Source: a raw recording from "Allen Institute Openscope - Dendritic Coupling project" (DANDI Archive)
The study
Awake head-fixed mice, free to run on a wheel, watch Gabor sequences and natural movies whose habitual patterns are violated in later sessions. Two depths of visual cortex are imaged together to compare apical dendrites with cell bodies.

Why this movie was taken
It is one recording of many, not chosen for what it shows, and may be uneventful. Female mouse 641331 (Rbp4-Cre;Camk2a-tTA;Ai93, 183 days), posteromedial visual area. Two-photon GCaMP6f in layer 5 pyramidal neurons; brighter means calcium rises. Left: nominal 21 µm, aimed at apical dendrites. Right: nominal 365 µm, aimed at cell bodies. Bright cells can ghost at the same spot in the other panel. Contrast is fixed but set separately for each panel. Clip 0 to 39.56 s, 135 frames, about 0.3 s apart; two raw frames averaged, smoothed (more on the right), 3-frame running mean, so brief events are blurred. Motion-corrected by the authors. Scale not recorded. Movies: 'worms' reversed 0.7-9.7 s; 'Touch of Evil' reversed then forward 10.7-19.7 s; 'Touch of Evil' reversed 20.7-29.7 s; 'flower' reversed then forward 30.7-39.6 s; 1 s blanks between. Running: 0-6 cm/s until 12 s, then about 0.

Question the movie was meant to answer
Does coupling between apical dendrites and somata depend on how well visual input matches predictions?

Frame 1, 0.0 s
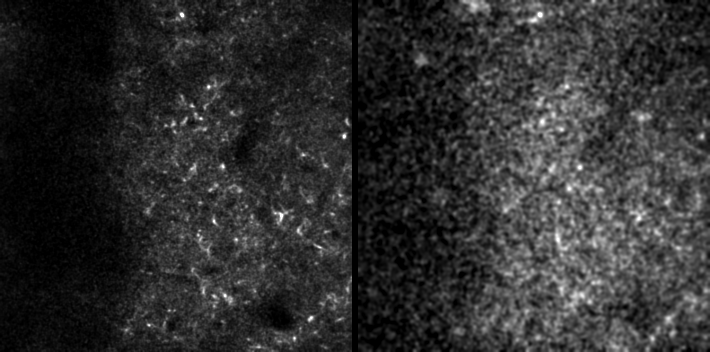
Layer 5 pyramidal neurons integrate two streams of input: feedforward drive reaches mainly their basal and perisomatic dendrites, while feedback and contextual input reaches the apical tuft in layer 1. In other work, back-propagating spikes combined with tuft input trigger dendritic calcium spikes and bursts, so tuft and soma can act together or partly apart. The experiment asks whether that coupling shifts when visual input breaks a learned prediction; GCaMP6f reports calcium entry in both compartments.

Just before the first clip, with the mouse awake and at most running slowly, the superficial plane holds short, branching dendritic segments and bright puncta, as expected where tufts spread and cross a thin optical section. Dark gaps among them are probably blood vessels, and the broad dark flank present at both depths is probably shadowed by a large surface vessel.

The deep plane shows diffuse neuropil and two soma-sized patches without a superficial twin, one within the shadowed flank and one at the upper edge, which are probably cell bodies. Its sharper structure, including puncta and a short process, largely repeats superficial dendrites in the same places, so most of it is probably ghost rather than coupled activity. One frame cannot separate active calcium from strong resting expression, so this is only a baseline.

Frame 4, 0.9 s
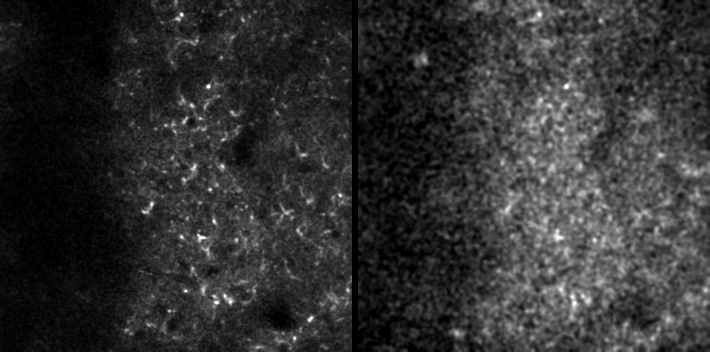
Calcium in the superficial dendrites is being redistributed segment by segment rather than rising across the whole plane. A bright forked segment and several neighbours on its side fade together, starting by 0.3 s. A branch near the upper edge appears by 0.6 s, and compact segments beside the shadowed flank and in the lower middle brighten most by 0.9 s.

This fits different tufts receiving different input while earlier calcium is cleared. In mouse primary visual cortex the branches of one layer 5 tuft nearly always light together (PMC6974354), so separate tufts are likelier than separate branches of one. The late brightening falls close to clip onset at 0.7 s, but the fading began earlier, and temporal averaging blurs the order. The fine pattern of inactive dendrites holds, so movement through focus explains little.

The sharp spots that brighten in the deep plane match these superficial segments in position, which strengthens the ghost reading: they are not evidence of tuft-soma coupling. Genuine deep activity has no superficial twin. The patch at the upper edge loses most of its extra calcium by 0.9 s, an elongated patch toward the far side peaks at 0.6 s, and the patch in the dark flank stays steady. The first two are probably deep layer 5 neurons ending or having brief bursts.

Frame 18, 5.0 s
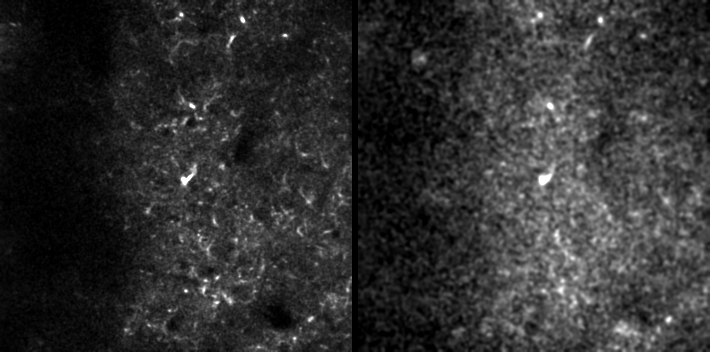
Layer 5 tufts are firing in short, separate bouts, each involving a different small set of branches. About 0.8 s into the reversed clip, scattered puncta in the lower middle brighten together. By 2.4 s a thick segment there, one beside the lower vessel and others have taken over, and by 3.2 s they have faded. At 5.0 s a forked segment is brightest. Calcium probably enters during brief dendritic spikes or back-propagating bursts and is then cleared.

Two spots near the upper edge light together by 1.8 s, fade, and return together by 4.4 s with the same time course, so they may belong to one tuft. This repetition makes axial shift a weaker explanation for them.

Nearly every sharp deep spot still mirrors a superficial one, as a ghost would. The exception is a diffuse, soma-sized patch beside the lower vessel. Its calcium starts climbing near 2.4 s while a superficial segment above it is bright, but peaks at 3.8 s, after that segment has gone dark by 3.2 s, and is about half gone by 5.0 s. A ghost cannot outlast its source, so this is probably a real layer 5 cell body firing. The segment and the soma could be one neuron, but a single overlap cannot show it.

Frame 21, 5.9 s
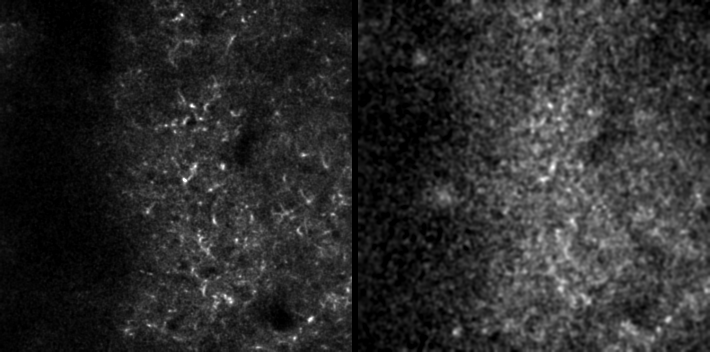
The active tuft branches are returning toward resting calcium in a staggered way. The small spots near the upper edge dim first, by 5.3 to 5.6 s, while the elongated branch below them, the forked segment and the bright spot above the fork stay high until 5.6 s and decline by 5.9 s. Temporal averaging stretches a brief event to about 0.9 s, so these flat tops need not mean prolonged entry; calcium influx has probably stopped, and pumps and buffers are clearing it. The fork's thin outline remains in place, so the loss is activity ending rather than the dendrite leaving the plane. The elongated branch and the spot above the fork also rose together at 5.0 s, which could mean one tuft or coincident input. The clip is still running, so no stimulus change explains the loss.

The deep copies of these spots fade in step, as ghosts would. Separately, a diffuse, soma-sized patch emerges at depth in the middle of the shadowed flank by 5.6 s and strengthens by 5.9 s, without a superficial twin. It is probably a layer 5 cell body starting to fire as those tuft branches quiet, but nothing links it to them, and its own tuft may be hidden in shadow.

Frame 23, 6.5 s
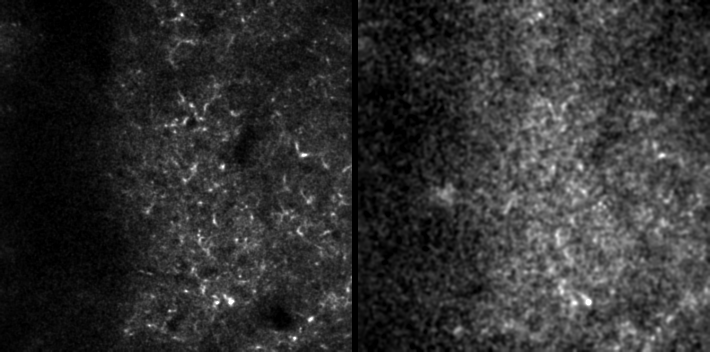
A new set of tuft branches has taken up calcium while the previous set finishes clearing. The forked segment dims further by 6.2 s and is a faint outline by 6.5 s. Between 6.2 and 6.5 s, an angled branch beside the central vessel brightens along both arms, and a pair of compact segments near the lower vessel becomes much brighter. Such a steep rise after little change suggests a dendritic spike or back-propagating burst rather than slow accumulation. The two sites are far apart, so they may be separate tufts sharing an input, or coincidence; the same clip is still playing.

The brightest new deep spots match both sites in position and timing, so they are probably ghosts and not somata firing with their tufts. The soma-like patch in the shadowed flank stays bright throughout, with no superficial twin. Its calcium therefore outlasts the fork's, consistent with continued firing or slow clearance in a larger compartment, although its resting level is uncertain.

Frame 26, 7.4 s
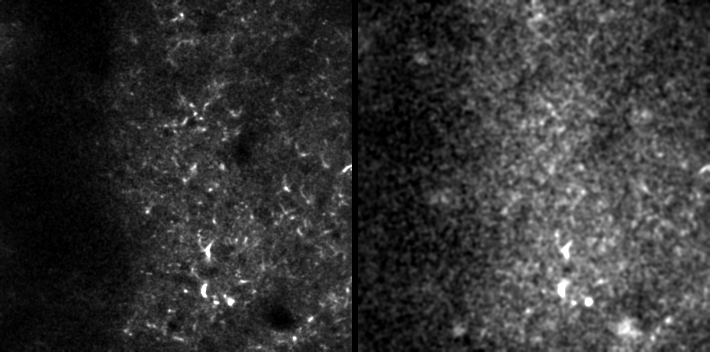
Calcium is spreading through a cluster of layer 5 tuft branches near the lower vessel. The compact pair lit by 6.5 s stays bright, a thick curved segment beside it joins by 6.8 s, and a Y-shaped branch point above follows by 7.1 s and stays bright at 7.4 s. This staggered recruitment with sustained calcium suggests a burst or dendritic spike engaging neighbouring branches, probably of one tuft, though convergent input to several tufts is possible. Meanwhile the angled branch by the central vessel clears and a curved segment at the far edge rises, so activity remains branch-specific.

The deep counterparts match in shape and timing, as ghosts would. The diffuse soma-sized patch beside the lower vessel, however, strengthens through 7.4 s with no bright overlying segment, making a genuine firing cell body more likely than before. Its rise overlaps the tuft cluster's, but one coincidence cannot show they are the same neuron. The patch in the shadowed flank fades, indicating that its earlier brightness was a calcium transient rather than fixed expression.

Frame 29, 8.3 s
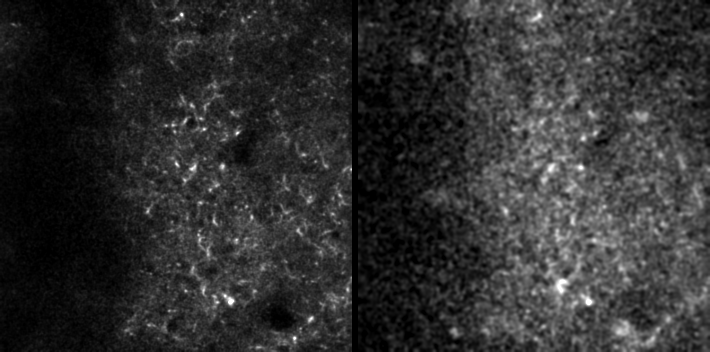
The tuft cluster near the lower vessel is ending its bout and clearing calcium as a deep structure beneath it becomes active. The Y-shaped branch point and thick curved segment are still bright at 7.7 s, lose much of their signal by 8.0 s and leave thin outlines by 8.3 s, while one neighbouring compact spot dips and rebrightens. The far-edge segment stays bright until 8.0 s, then drops. Meanwhile a small branch by the central vessel brightens. Calcium influx has probably stopped in the cluster, since its outlines and the inactive dendrites around it stay in place.

At depth, the copy of the Y fades in step, as a ghost should. Beside the curved segment's copy, however, a hooked signal rises at 8.0 s and is stronger at 8.3 s, slightly displaced from the dendrite, which is dimming. No superficial source has that position or timing, so a genuine layer 5 soma or thick dendrite is probably firing; its earlier level may have been masked by the ghost. The soma-like patch beside the lower vessel loses about half its extra calcium between 7.4 and 8.3 s, confirming a transient, but its decline alongside the cluster cannot identify them as one neuron.

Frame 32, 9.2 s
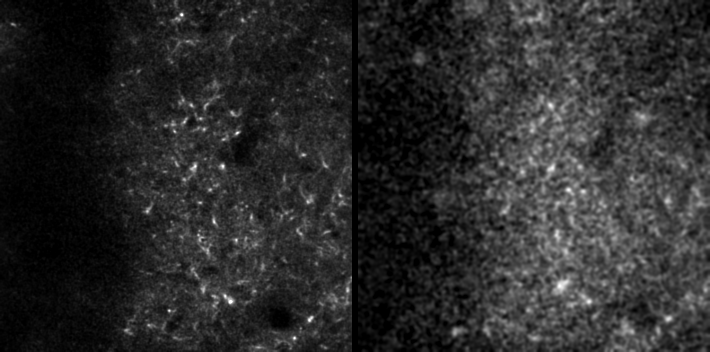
Layer 5 tuft activity is subsiding near the end of the reversed clip, with only a few branches still carrying raised calcium. The compact spot of the lower cluster stays bright through 8.9 s and dims by 9.2 s, well after the Y-shaped branch point, so its calcium entry probably restarted locally after the dip at 8.0 s. A small branch by the central vessel and a short mid-field segment also peak at 8.6 to 8.9 s and are fading by 9.2 s, in step with each other. The pattern of inactive dendrites is unchanged, so this is activity rather than movement through focus.

At depth, the compact spot's copy falls in step, as a ghost should. The hooked signal behaves differently: it is strongest at 8.6 s, then fades gradually and loses its hook, leaving a diffuse patch at 9.2 s under a dendrite already at rest. That slow fall, unlike any superficial trace there, fits calcium clearing from a real layer 5 soma or thick dendrite after a burst. The soma-like patch beside the lower vessel keeps dimming, while one to the side of the central vessel persists without an obvious superficial twin; steady expression could explain it.

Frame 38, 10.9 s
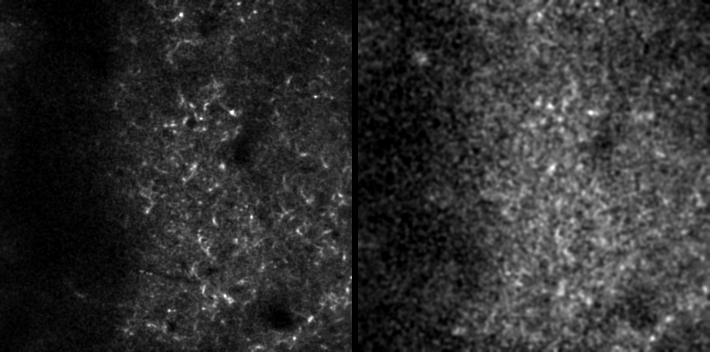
Layer 5 tufts stay quiet through the end of the clip and most of the blank, so losing the movie evokes no plane-wide calcium response. A far-side branch and a spot in the lower cluster brighten at 9.7 to 10.0 s, then fade by 10.3 s. By 10.9 s the fork above the central vessel brightens sharply at one end, together with two small far-side spots and a faint branch in the flank. This is probably calcium entry in one tuft or several tufts sharing input. It falls close to the 10.7 s clip onset, but averaging prevents calling it a visual response. The brighter branches have matching deep spots, probably ghosts.

At depth, the patch high in the shadowed flank stays within its usual small fluctuations through the blank. It is a different patch from the mid-flank one that flared near 6.5 s, which stays low now, so no second somatic transient is shown; the upper patch may be a cell body with strong resting signal. The diffuse patch left by the hooked signal is mostly gone by 10.3 s, consistent with calcium clearance. The patch beside the central vessel also changes too little to separate firing from steady expression.

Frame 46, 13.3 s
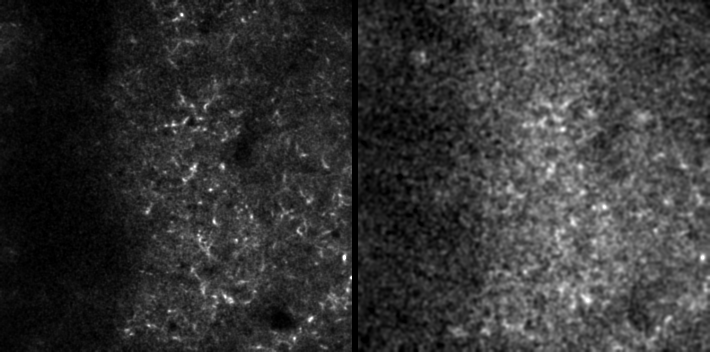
Several separate tuft branches end a brief bout of calcium entry at about the moment the mouse stops running. The end of the fork above the central vessel peaks at 11.2 to 11.5 s, is still bright at 11.8 s and falls sharply by 12.1 s. A far-edge spot and a faint branch within the shadowed flank brighten by 11.2 s and fade over the same step, and two small far-side spots end slightly earlier. Locomotion and arousal modulate visual cortex in other work, so a shared input may have weakened as running stopped near 12 s. The walking was slow, however, about 2 cm/s, and averaging stretches brief events to about this length, so the bout may have ended by itself. Inactive dendrites keep their pattern, making a postural axial shift unlikely. The clip is still playing, and the far-edge spot returns by 13.3 s with the mouse still.

The fork's and far-edge spot's deep copies follow in step, as ghosts would. The patch beside the central vessel brightens slightly near 12.7 s and is back to its usual level by 13.3 s with no bright superficial twin. The change is barely above the noise, so it hints at somatic firing but does not show it. The upper flank patch stays comparatively stable.

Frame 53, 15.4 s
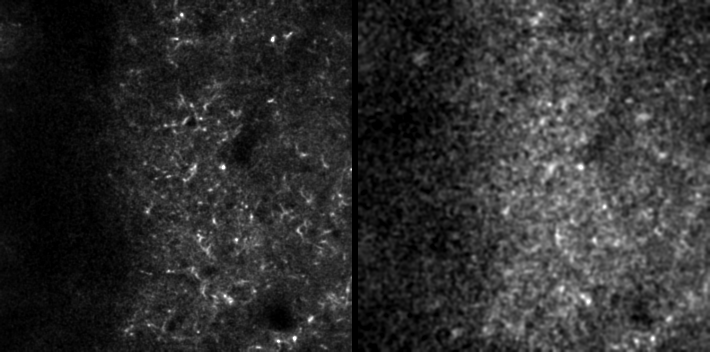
Layer 5 tuft branches keep taking up calcium in brief, local bouts although the mouse is now still, which weakens the idea that losing locomotor drive ended the earlier bout. The far-edge spot shuts off between 14.2 and 14.5 s, while a compact lower-middle segment lights by 13.9 s and fades by 15.1 s. Three neighbouring far-side segments brighten together by 14.2 s, stay bright at 14.8 s and drop together by 15.1 s. The two small far-side spots that lit with the fork at 10.9 s return with them. This shared time course suggests a dendritic spike or back-propagating burst in one tuft, though common input to several is possible.

From 15.1 s a spot beside the central vessel brightens, a pair near the upper edge appears, and several sites scattered from the upper edge to the lower middle rise modestly in the same step. These scattered sites may be one tuft crossing the section repeatedly. If the clip changes direction midway, near 15.2 s, this is close to that switch, but averaging and one occurrence cannot make it a response. The pair is not the one seen at 2.4 and 4.4 s: its brighter member is a different spot.

The sharp deep signals follow in step, as ghosts would. The upper flank patch persists within its usual range, so no somatic transient clearly accompanies these bouts.

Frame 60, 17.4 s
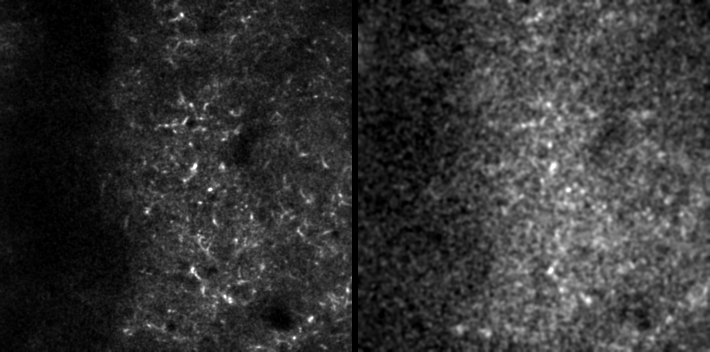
Layer 5 tufts finish one set of local bouts, pass through a quiet spell, and then begin another in different branches. The pair near the upper edge stays bright at 15.6 s and drops together by 15.9 s. The scattered sites from the upper edge to the lower middle, together with the spot beside the central vessel, also peak by 15.6 s and lose most of their extra signal over the next step or two. This suits one or a few tufts ending a brief calcium event. Few branches are active by 16.5 s. An elongated mid-field segment and a compact spot below it then brighten by 17.1 s, and a branch near the lower vessel rises steeply only at 17.4 s, so local spikes or bursts probably start separately. All this falls in the clip's second half, with no plane-wide response.

The sharp deep signals again follow as ghosts would. The soma-like patches in the upper flank and beside the central vessel are present through 16.8 s and look somewhat weaker by 17.4 s as new branches brighten above. The dips are small against their ordinary fluctuation, so neither somatic calcium clearance nor movement needs to be invoked.

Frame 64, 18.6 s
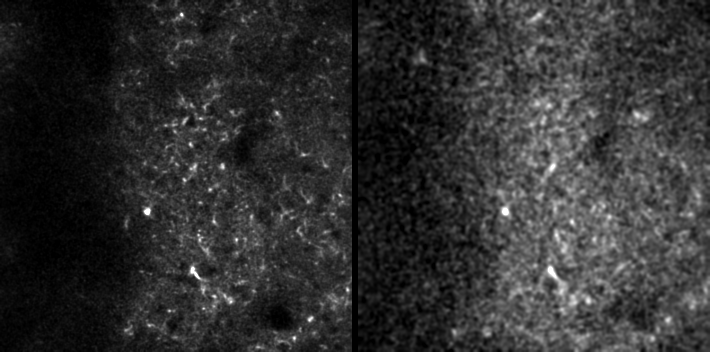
Two tuft branches take up calcium strongly but separately late in the clip's second half. The branch near the lower vessel brightens further by 17.7 s, stays high through 18.3 s and thins slightly by 18.6 s. A punctum at the flank's edge and another above the mid-field brighten with it from 17.7 to 18.0 s, although far apart, so they may be parts of one tuft or share input. A compact segment beside the shadowed flank starts only at 18.3 s and is far brighter at 18.6 s. The stagger suits separate dendritic spikes or back-propagating bursts, and the deep twins keep step, as ghosts would.

The elongated mid-field segment fades superficially by 18.3 s, yet at 18.6 s its deep counterpart looks like a longer slanted process. A real deep dendrite may lie there, but the excess is brief and only modestly above noise.

The soma-like patches in the upper flank and beside the central vessel recover slightly by 18.0 s, the latter before a small superficial spot appears nearby at 18.6 s. These changes stay close to their usual fluctuation, and the pattern of inactive dendrites is steady, so they show neither shared somatic firing nor axial movement.

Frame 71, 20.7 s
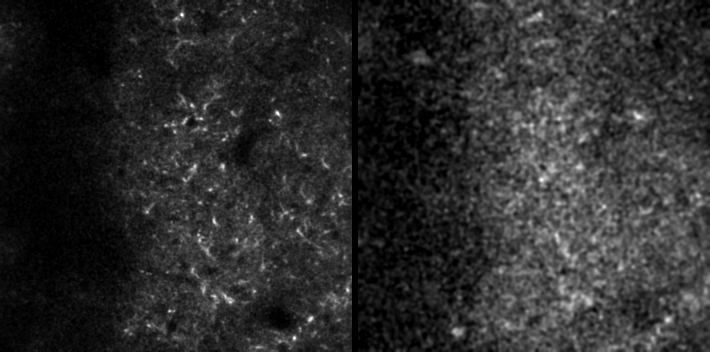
Layer 5 tufts end two local bouts and begin another whose calcium outlasts the clip. Calcium in the branch near the lower vessel collapses by 18.9 s, while the compact segment beside the flank holds until 19.2 s and fades by 19.8 s. A segment beside the central vessel rises from 18.6 s, peaks by 19.5 s and then falls smoothly through the blank, losing half its extra calcium in a little under 1 s and keeping about a third at 20.7 s. This slower tail suggests a stronger burst followed by clearance, and needs no continued input after the screen goes blank. Its fall begins near clip offset at 19.7 s, but one event cannot tie it to the stimulus.

Its sharp deep twin follows in step, probably as a ghost over the soma-like patch there, which remains visible at 20.7 s. Somatic coupling is therefore hidden. The mid-field segment rebrightens at both depths by 19.5 to 20.1 s, weakening my case for a separate deep dendrite.

A soma-sized patch near the flank's lower edge strengthens modestly by 19.5 s, holds through 20.1 s and eases by 20.7 s without a superficial twin, so it is possibly another active cell body. No plane-wide response marks clip offset.

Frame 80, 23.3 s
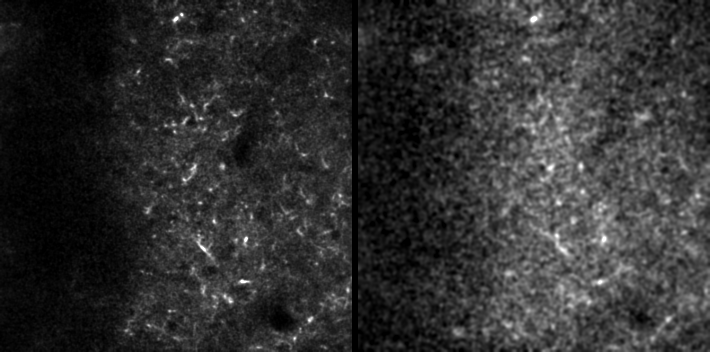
Layer 5 tufts stay mostly quiet for the first 2 s of the new clip, then several distant branches take up calcium almost together. Between 23.0 and 23.3 s two spots near the upper edge, the elongated mid-field segment, a compact spot beside it and a short segment below all brighten steeply, and another spot toward the flank begins to rise. Their synchrony suggests one tuft crossing the section at several points, shared input or widespread bursts; axial movement is less likely because inactive dendrites hold their pattern. These upper-edge spots are not the pair that lit at 2.4 and 4.4 s, which stays dark now, so they add nothing to whether that pair belongs to one tuft.

The sharp deep signals follow, as ghosts would.

The patch beside the central vessel is still raised at 21.6 s, when its overlying segment has nearly faded, and dims by 22.4 s. A somatic transient outlasting the tuft signal is possible, but the excess is only a little above the patch's usual fluctuation and does not link the two as one neuron. The upper flank patch stays within its usual range, and the lower one returns to rest after its modest rise.

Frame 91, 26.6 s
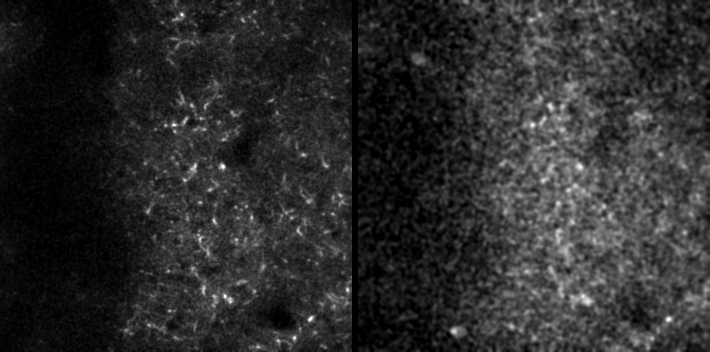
One set of tuft branches hands over to another, and a layer 5 cell body then fires. The mid-field segment, its neighbouring compact spot and the short segment below brighten further by 23.9 s and collapse by 24.5 s. In that same step a second group lights together: a beaded branch in the mid-field, a spot near the upper edge, one above the central vessel and one in the lower middle. They are brightest by 24.8 s and decline gradually over the next 1.5 s. The same sites rose together at 15.1 to 15.6 s, so this is a recurring group, most simply one tuft crossing the thin section repeatedly. In primary visual cortex, branches of one layer 5 tuft are similarly synchronous (PMC6974354). Two tufts sharing input remain possible, but axial movement does not fit, because inactive dendrites hold their pattern.

The patch at the flank's lower edge jumps to strong brightness by 25.4 s, holds at 26.0 s and has lost most of its extra signal by 26.3 s, with no superficial twin. This is a clear somatic transient and suggests a spike burst, though smaller than that beside the lower vessel at 7.4 s. It starts about 0.9 s after the tuft group and did not accompany the group's earlier event, so nothing makes them one neuron; its own tuft may be shadowed or out of plane. The upper flank patch barely changes, and the clip runs unchanged throughout.

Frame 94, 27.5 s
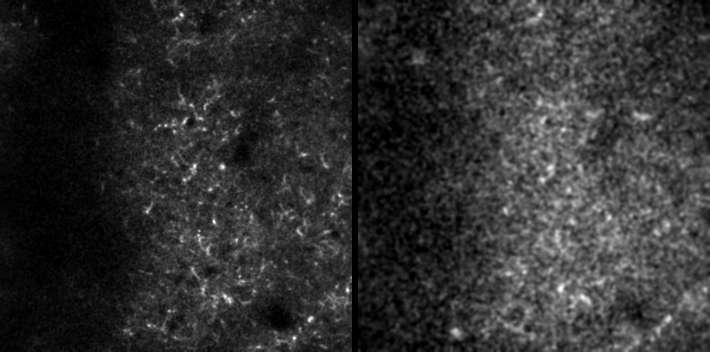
Layer 5 activity stays low at both depths, with no new strong tuft event. The probable cell body at the flank's lower edge keeps only a small, fluctuating residue of calcium, its burst having largely cleared before 26.6 s. This fits pumps removing calcium rather than a second strong round of firing, while the upper flank patch stays near its usual level.

In the tufts, the compact spot below the central vessel weakens modestly, and its deep copy fades with it, as a ghost should. The fork above the vessel is essentially unchanged. Small differences at depth, including in the mid-field segment's copy and in the patch beside the central vessel, stay within ordinary frame-to-frame fluctuation, so I would not call them dendritic or somatic activity. The same reversed clip continues, so visual drive alone does not keep these branches engaged.

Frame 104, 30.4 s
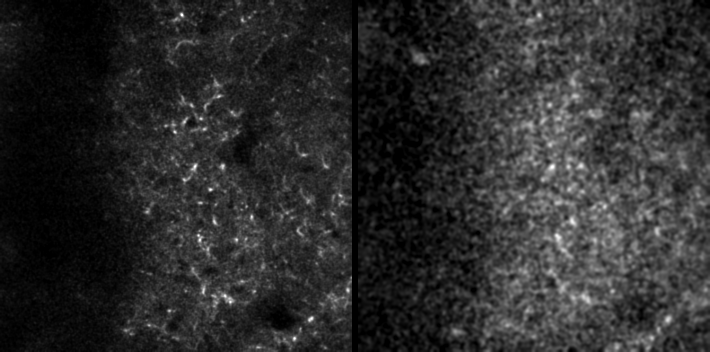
Layer 5 tufts produce one brief, well-synchronized bout near the end of the clip, followed by weaker activity that spans its offset. By 28.0 s two adjoining compact spots near the lower vessel and an isolated spot closer to the flank are intensely bright. All remain so through 28.6 s and are lost by 29.2 s, while the thin branch above them brightens only slightly. That length is close to what averaging makes of a single brief event, so calcium probably entered for well under 1 s. The shared onset and end suggest a dendritic spike or back-propagating burst crossing the section at several points of one tuft, though common input to several tufts is possible. The exact deep twins of the spots are probably ghosts.

A far-side segment then rises at 29.2 s, stays raised across the 29.7 s offset and fades by 30.1 s, so neither its start nor its end is clearly tied to the screen.

At depth, the upper flank patch stays visible within its usual fluctuations, and the patch beside the central vessel shows no transient. The slanted mid-field process seen there from 29.5 s repeats the overlying dendrite and adds no case for a deep one. No plane-wide response marks the blank.

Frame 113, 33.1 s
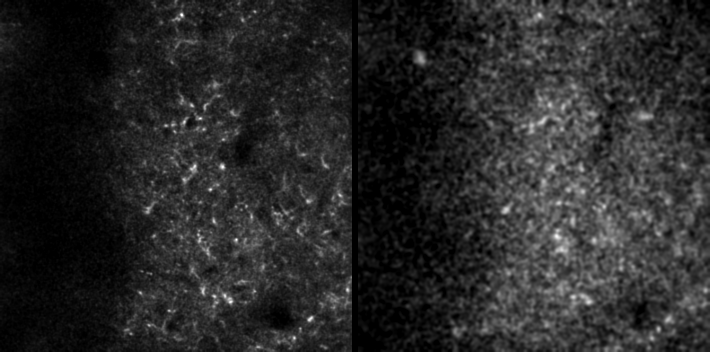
Two groups of layer 5 tuft branches take up calcium early in the new clip. The fork tip above the central vessel brightens abruptly by 30.7 s together with a thin branch farther up; both dip near 31.6 s, peak again at 32.2 s and are at rest by 33.1 s. The two humps suggest repeated bursts in one tuft rather than one long plateau. Averaging hides whether the rise preceded the clip at 30.7 s, and this tip did not light at the earlier onsets, so it is at best a weak candidate visual response. A row of far-side segments is bright at 31.3 to 31.9 s and dims together by 32.2 s. These are the forked segment and neighbours that were bright as the recording began, so the same group has been engaged again, consistent with one tuft or a repeated shared input.

The deep twins of both groups keep step, as ghosts would. The probable soma at the flank's lower edge, the patch beside the central vessel and the upper flank patch change by little more than their ordinary fluctuation. No somatic transient can therefore be set against these tuft bouts, though a weak one could be hidden in the noise.

